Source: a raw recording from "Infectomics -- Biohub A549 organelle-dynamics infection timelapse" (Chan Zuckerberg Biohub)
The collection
Live A549 human lung adenocarcinoma cells carrying fluorescent reporters are filmed in 3D over time on Mantis, a combined label-free and light-sheet microscope, to follow organelles with and without virus. With this marker there are 45 dengue fields (five wells, MOI 5) and 9 uninfected control fields (one well). Nobody chose this field for what it shows, and fields of one well can overlap.
This movie: dengue virus, MOI 5. Left panel, fluorescence: green is SEC61B (endoplasmic reticulum); magenta is pAL40, a viral infection reporter. From general knowledge, not the record, sensors of this kind are anchored in the endoplasmic reticulum and move into the nucleus once the viral protease cuts them. Right panel: label-free phase of the same field, one plane. 67 frames, 30 min apart, 3 to 36 h after infection (taking the archive's 'hours post perturbation' as the first frame); 0.227 µm per pixel. Fluorescence is a projection that may not span the cells' whole depth, reduced in size, gamma 0.7, fixed contrast; the brightest parts can saturate. Bleaching, drift and focus are not corrected.

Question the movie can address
Do the reporter's location, the endoplasmic reticulum signal and the cells' shape change over this period, and if so when and in which cells?

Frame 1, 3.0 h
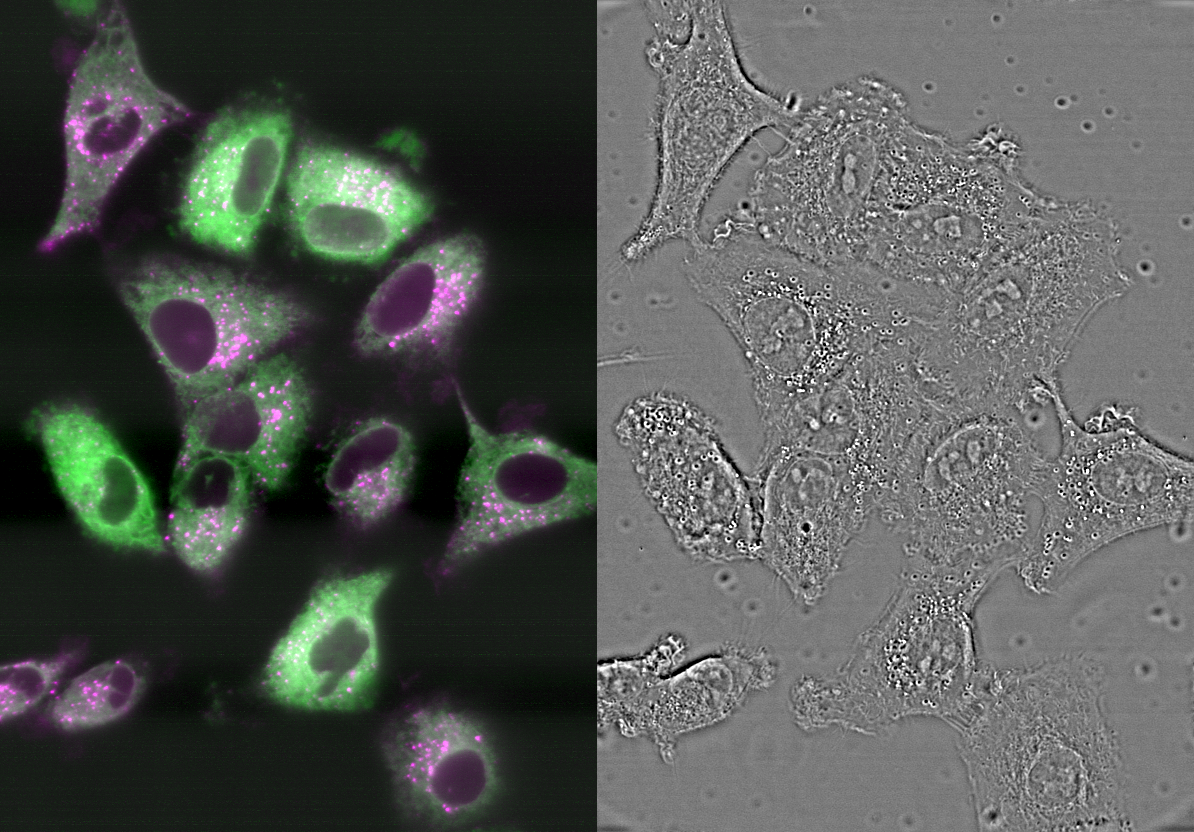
These A549 lung epithelial cells are still at baseline, with no clear sign that dengue virus has taken over their endoplasmic reticulum (ER). SEC61B, a subunit of the translocon through which new proteins enter the ER, marks a dense network around each nucleus that thins toward the cell edge and continues into the nuclear envelope, seen as a rim in several cells. Its level differs widely between cells, probably reflecting uneven expression of the tag.

From other work, dengue enters through endosomes, its RNA is translated at the ER, and the viral NS2B-NS3 protease cuts the resulting polyprotein; replication then proceeds in invaginated ER membranes. If pAL40 works like similar sensors, the same protease should release it into the nucleus, so the movie can time infection cell by cell.

At 3 h, most pAL40 is a diffuse cytoplasmic haze that follows the SEC61B network, as expected of uncut reporter tethered in the ER. Bright puncta clustered beside the nucleus are conspicuous but hold only about a tenth of the cytoplasmic signal; they may be reporter in lysosomes or aggregates, and uninfected cells of the same experiment have them too. The weak nuclear signal is about 0.4 of the cytoplasmic level, much as in uninfected cells, so it is probably basal leakage or background, not protease activity. Most cells are well spread, with distinct nucleoli and abundant perinuclear granules, probably lipid droplets or vesicles.

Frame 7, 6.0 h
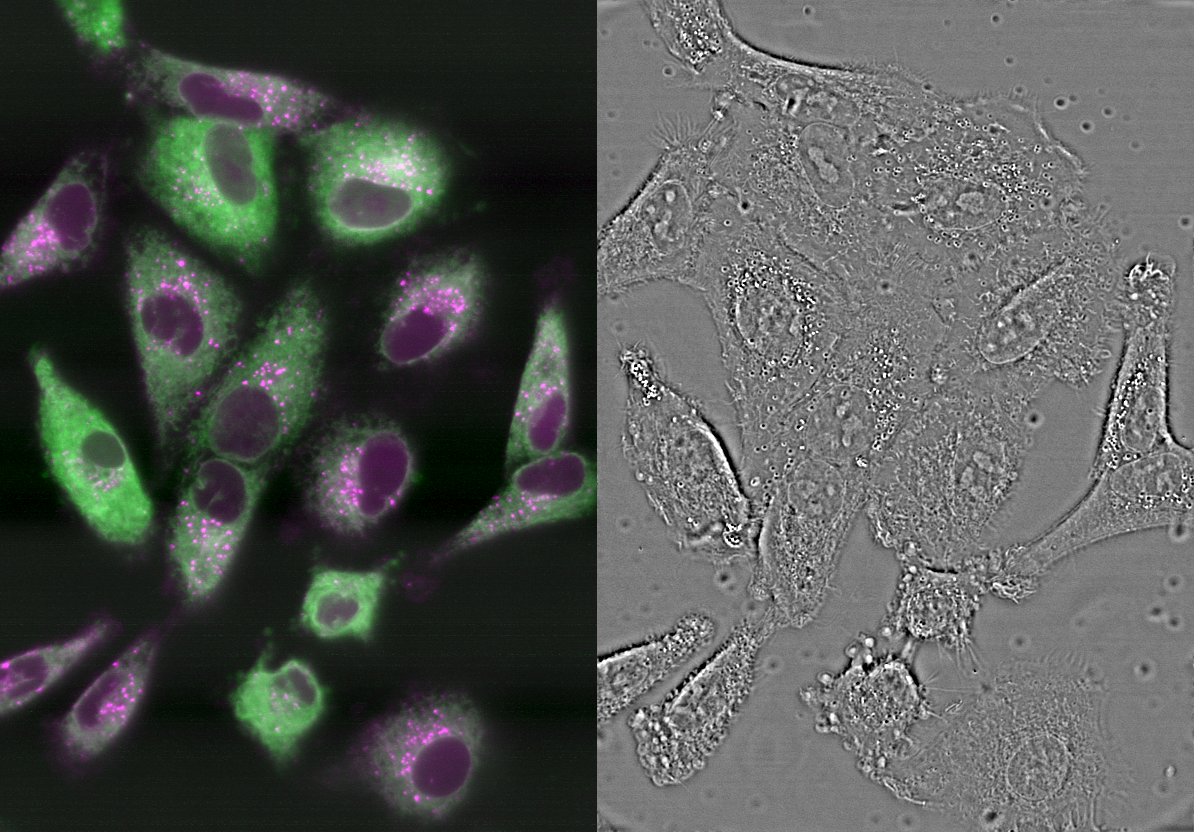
The cells are still cycling: three divide in these 3 h, with no sign yet that dengue has disrupted them. The cell at the upper left is replaced by two small round daughters at 3.5 h, which are respreading by 4.0 h. A cell at the right edge is round at 4.5 h and two cells by 5.0 h, and the SEC61B-bright lower cell rounds at 5.5 h and is a pair at 6.0 h, still compact and blebbed. The rounding is therefore mitotic, not virus-induced death. In the rounded cells, SEC61B-marked ER surrounds a darker centre, probably the chromosomes, and nuclear outlines return in the daughters.

Both daughters inherit pAL40 puncta, as expected for cytoplasmic vesicles or aggregates. The weak nuclear signal persists without a clear rise in any cell, so there is no evidence of viral protease cleavage yet. Because mitosis opens the nucleus, a later nuclear rise will be most convincing in cells that have not just divided.

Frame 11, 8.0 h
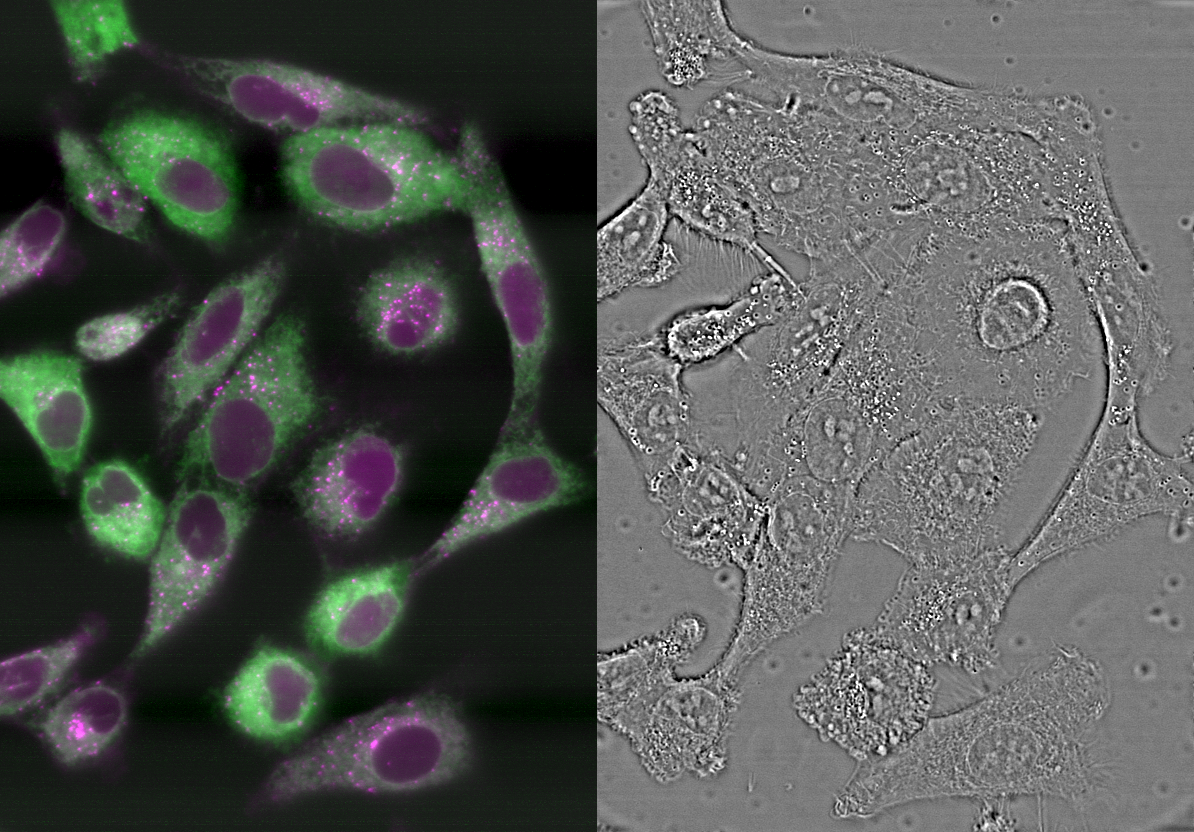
Two more cells complete mitosis, so the cell cycle is still running at 8 h with no visible remodelling of the ER by dengue. By 6.5 h the SEC61B-bright left cell has rounded and its granular neighbour has retracted. Each is a pair at 7.0 h, and the granular cell's daughters respread by 8.0 h.

These divisions also show that the weak nuclear pAL40 signal is not mere background. At 6.5 h the granular cell's nuclear region goes dark, then the signal returns inside its daughters' re-formed nuclei by 7.5 h. That fits a soluble nuclear pool that disperses when the envelope breaks down, is excluded from condensed chromosomes and is probably re-imported. Its presence since 3 h, and at a similar level in uninfected cells, argues for basal leakage rather than viral cleavage.

The undivided cell right of centre shows a modestly stronger nuclear signal from 7.0 h. It could be early protease activity, but a change in nuclear thickness or focus could do the same, so it needs to persist.

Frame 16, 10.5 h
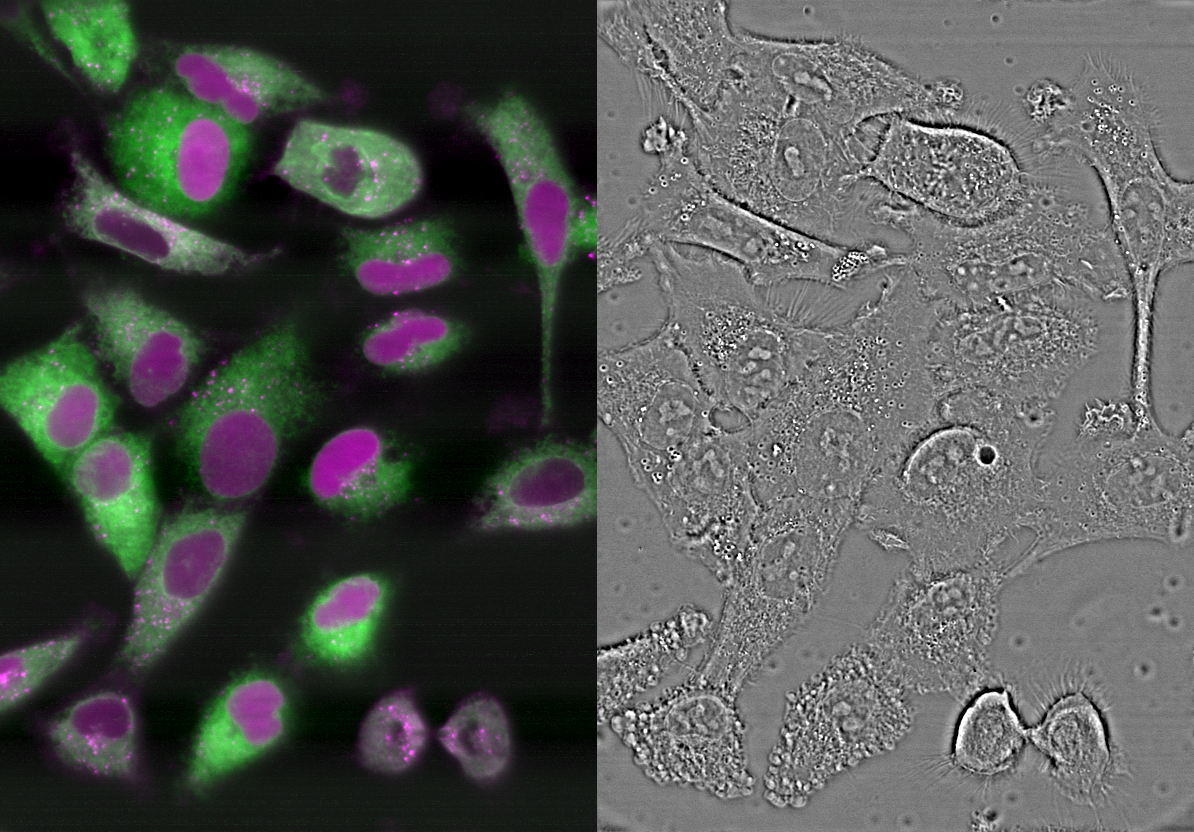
Dengue's protease now appears active in most cells of the field, though unevenly. From 8.0 to 10.5 h nuclear pAL40 roughly triples in the undivided, SEC61B-bright upper-left cell and doubles in the cell right of centre suspected at 8 h, while the cytoplasmic haze of both falls by about 40 to 60%, as expected if NS2B-NS3 frees reporter from the ER for nuclear import. By 10.5 h about two thirds of nuclei are clearly brighter than their own cytoplasm. Puncta fade too, but they also fade in uninfected fields, so they say little about cleavage. The timing matches a similar reporter in dengue-infected U2OS cells, which begins to move at about 8 h and does not move in mock-infected cells [PMC9640912]. A thicker nucleus may add to the signal in the domed right-of-centre cell, but the upper-left cell stays spread. The elongated left cell and the lower right cell remain dim, so this is not a field-wide brightness change; timing probably reflects uneven viral uptake or replication.

Division continues even so. The domed cell above enters mitosis by 9.0 h and splits by 9.5 h; its daughters' nuclei refill more brightly than the mother's by 10.0 h. The upper cell, already nuclear-positive, rounds at 10.5 h and its pool disperses, while the still-dim bottom cell is in cytokinesis. SEC61B shows no clear ER remodelling.

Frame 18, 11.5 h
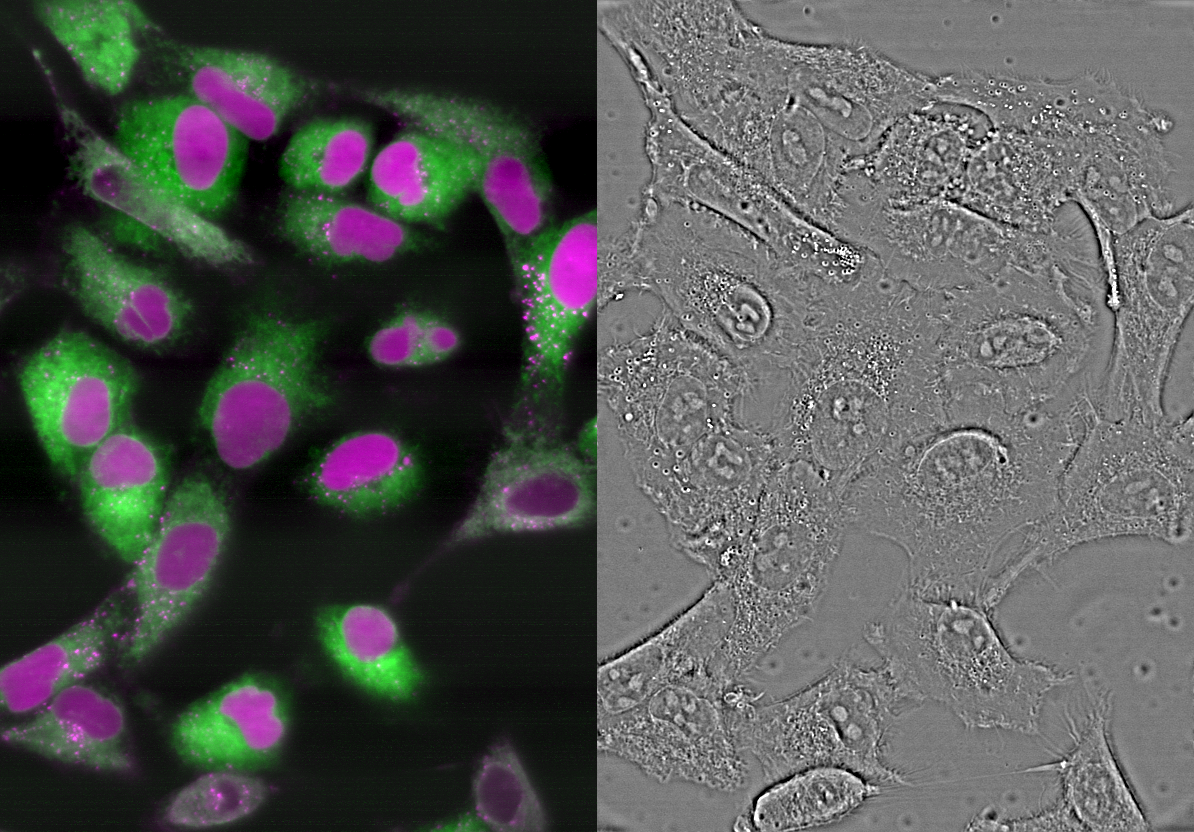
The upper cell has completed mitosis and its daughters have rebuilt the nuclear pAL40 pool. Small, compact nuclei hold reporter at 11.0 h, and by 11.5 h they have enlarged and filled brightly, probably through re-import as the envelopes re-formed; new cleavage could add to this. The bottom cell's daughters, still linked by a thin strand, are an informative contrast: their nuclei stay dim. Division alone therefore does not produce strong nuclear signal; the mother's prior reporter state seems to matter more.

Among undivided cells, the large central nucleus and the lower-left nucleus brighten modestly, consistent with rising protease activity, while the elongated left cell and the lower right cell remain dim. A cell moving in from the right edge has the brightest nucleus yet keeps abundant puncta, so puncta and strong nuclear reporter can coexist; its activation time is unknown.

SEC61B still shows no clear ER remodelling, and the cells remain spread and motile. One post-mitotic nucleus has become strongly lobed, for an unclear reason.

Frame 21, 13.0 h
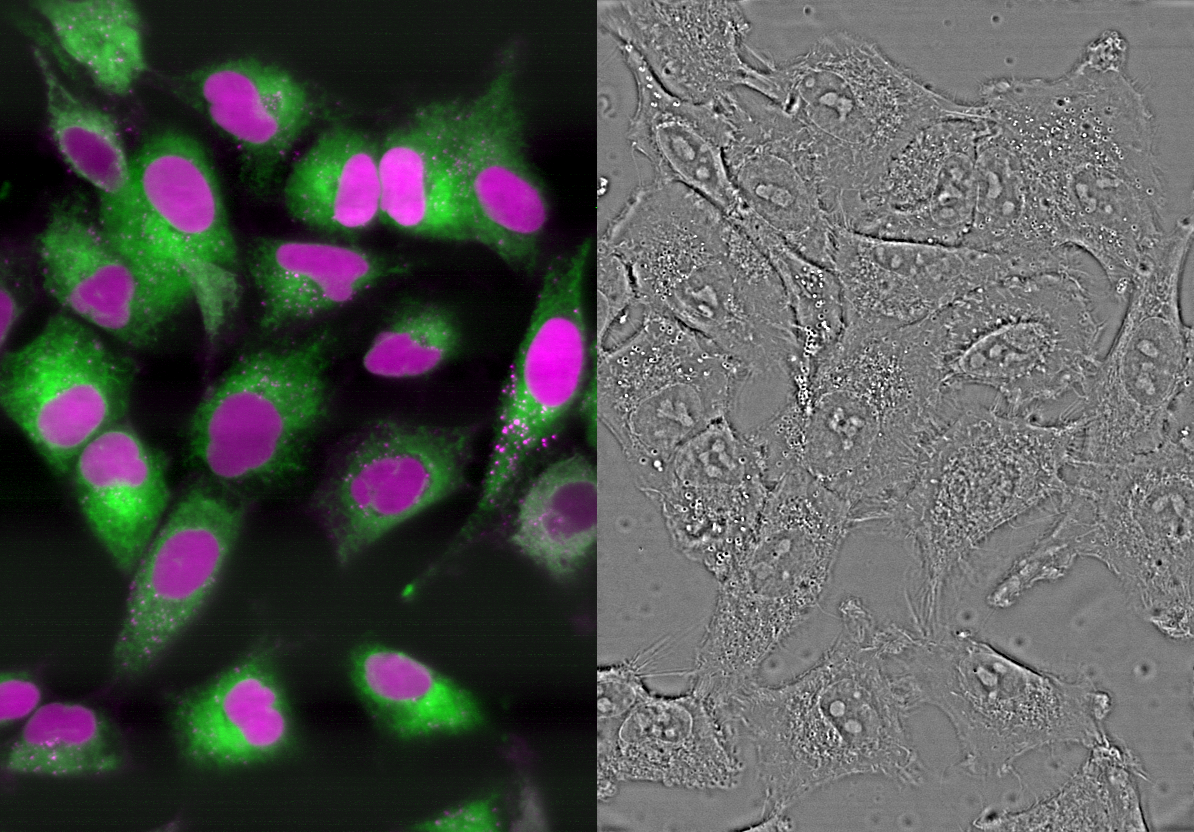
Protease activity is still spreading through the field: by 13.0 h nearly every nucleus is brighter than its cytoplasm. The elongated left cell, dim at 10.5 h, now converts, its nuclear signal nearly doubling while its haze falls, although the cell is also shortening. The upper daughters, re-spread and pressed together, stay very bright, and their undivided right-hand neighbour brightens gradually, consistent with new cleavage. The lower right cell remains the best uncleaved reference: pAL40 haze overlaps its SEC61B network, around a dim nucleus.

The right-of-centre cell changes in the other direction. It relaxes from a dome at 12.0 h to a broad, flat sheet by 13.0 h, and its nucleus dims by about 30%, wrinkles and loses distinct nucleoli. A flatter nucleus holds less reporter along the projection, and early prophase would also fit. Loss of cleaved reporter is unlikely, since the nucleus still holds several times the cytoplasmic level.

The lobed post-mitotic nucleus near the centre regains a compact, notched form, arguing against apoptotic fragmentation. I see no completed new division, death or clear ER remodelling.

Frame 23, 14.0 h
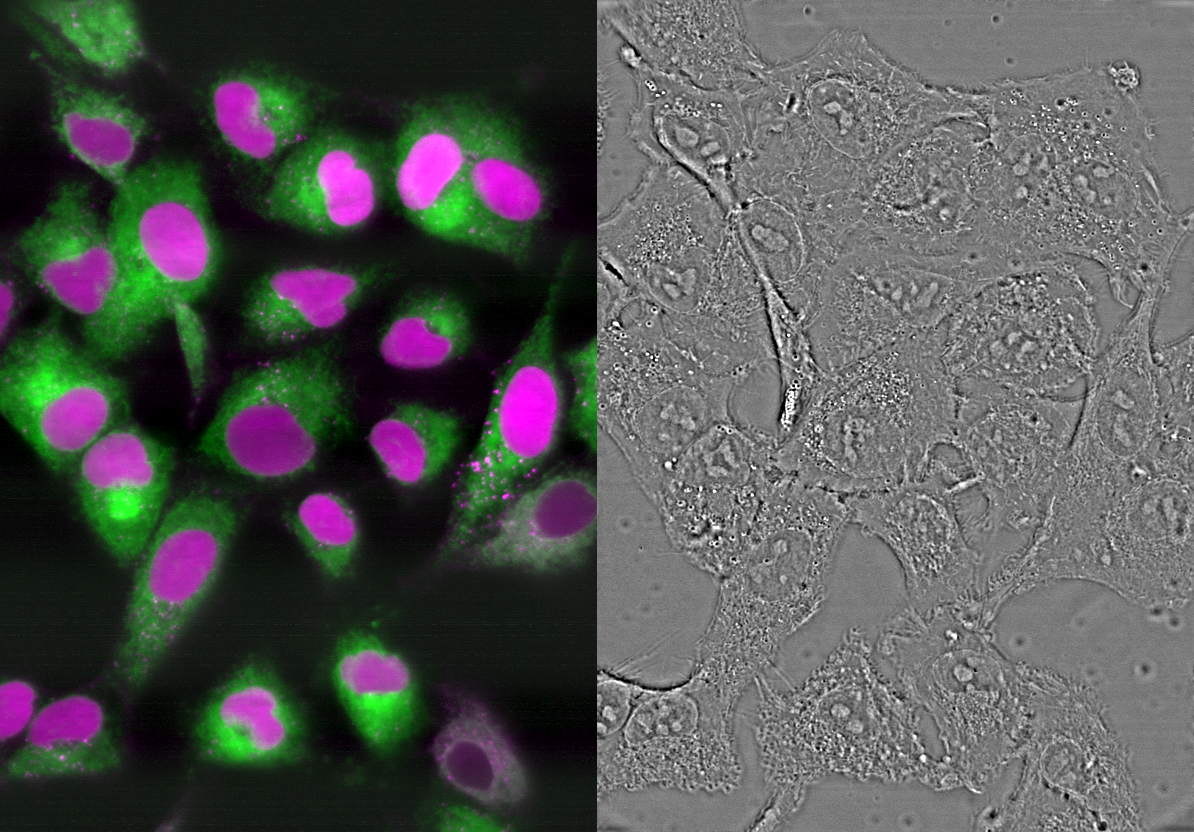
The right-of-centre cell divides within this hour, showing that its raised nuclear pAL40 has not blocked the cell cycle. By 13.5 h it is furrowed in cytokinesis, held by retraction fibres, with its nuclear pool dispersed. Its wrinkled nucleus at 13.0 h was therefore probably in prophase. By 14.0 h its two daughters are respreading, and their small nuclei are brighter than the mother's at 13.0 h but about as bright as hers at 12.0 h. That speed and level favour re-import of existing reporter over new cleavage.

The upper daughters move apart and keep bright nuclei. The lower right cell and another cell entering at the bottom edge retain dim nuclei surrounded by pAL40 haze, so uncleaved reporter still seems to predominate there.

In one lower-left cell, SEC61B condenses into a compact focus beside the nucleus by 14.0 h. This could be early ER remodelling or simply stacked ER, so it needs to persist.

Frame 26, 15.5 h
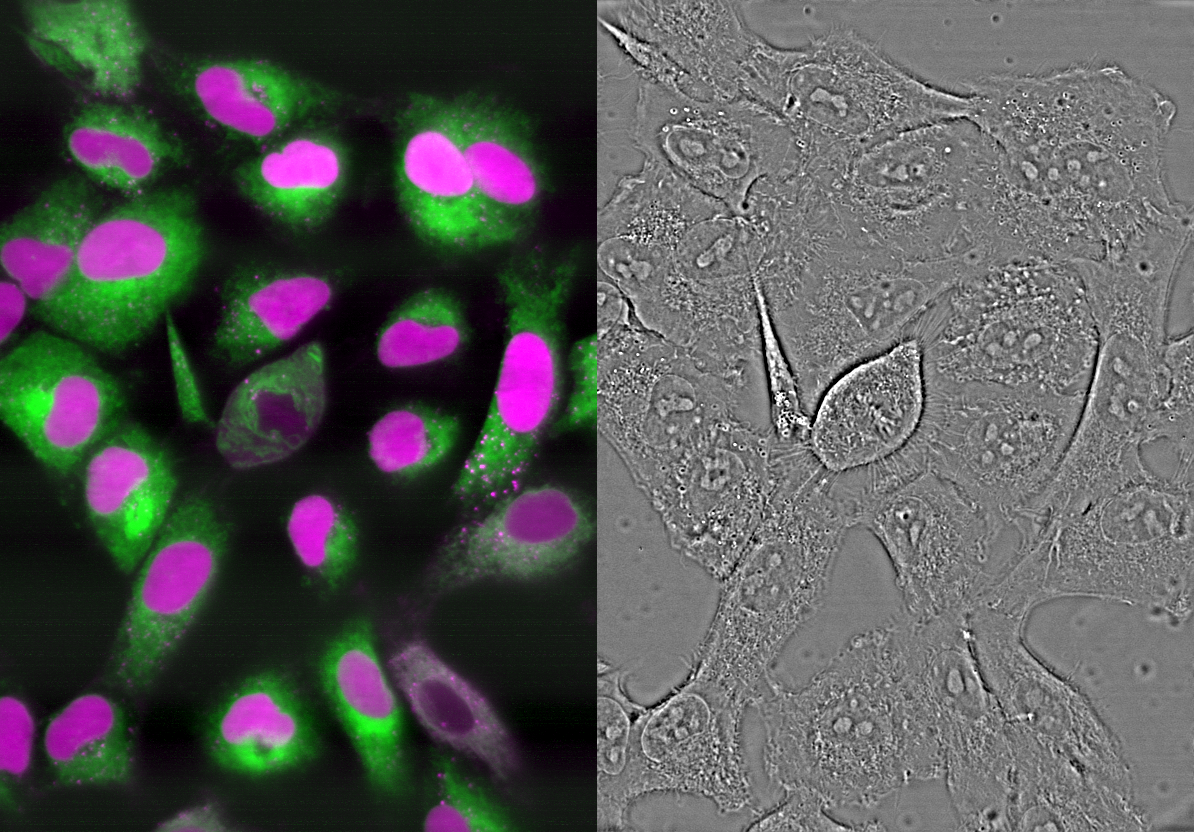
The large central cell enters mitosis at about 15.5 h, so the cell cycle still runs in this field. Its nucleus is intact but rounder at 15.0 h; half an hour later the cell has contracted onto retraction fibres, its pAL40 pool has dispersed, and SEC61B lies in curved sheets around an ER-free centre, probably the chromosomes and spindle. This is abrupt mitotic ER reorganisation, not evidence of viral remodelling. The nucleus was large and dim beforehand, so its low signal need not mean little cleavage.

The lower right cell nearest the edge, my uncleaved reference so far, probably begins to convert: its nuclear pAL40 rises by about half from 14.0 to 15.5 h and overtakes its still-visible cytoplasmic haze. Its elongated neighbour keeps a dark nucleus within pAL40 haze. The upper nuclei become brighter still, which could reflect continuing cleavage or nuclear compaction.

One of the right-of-centre daughters has a scalloped nucleus at 14.5 to 15.0 h that is smoother by 15.5 h, probably post-mitotic reshaping. The elongated left cell has drawn in, and what was probably its trailing process remains as a SEC61B-filled spindle without a nucleus.

The lower-left SEC61B focus persists but stretches into a crescent against the nucleus. Similar dense ER beside notched nuclei elsewhere makes this suggestive, not specific to dengue.

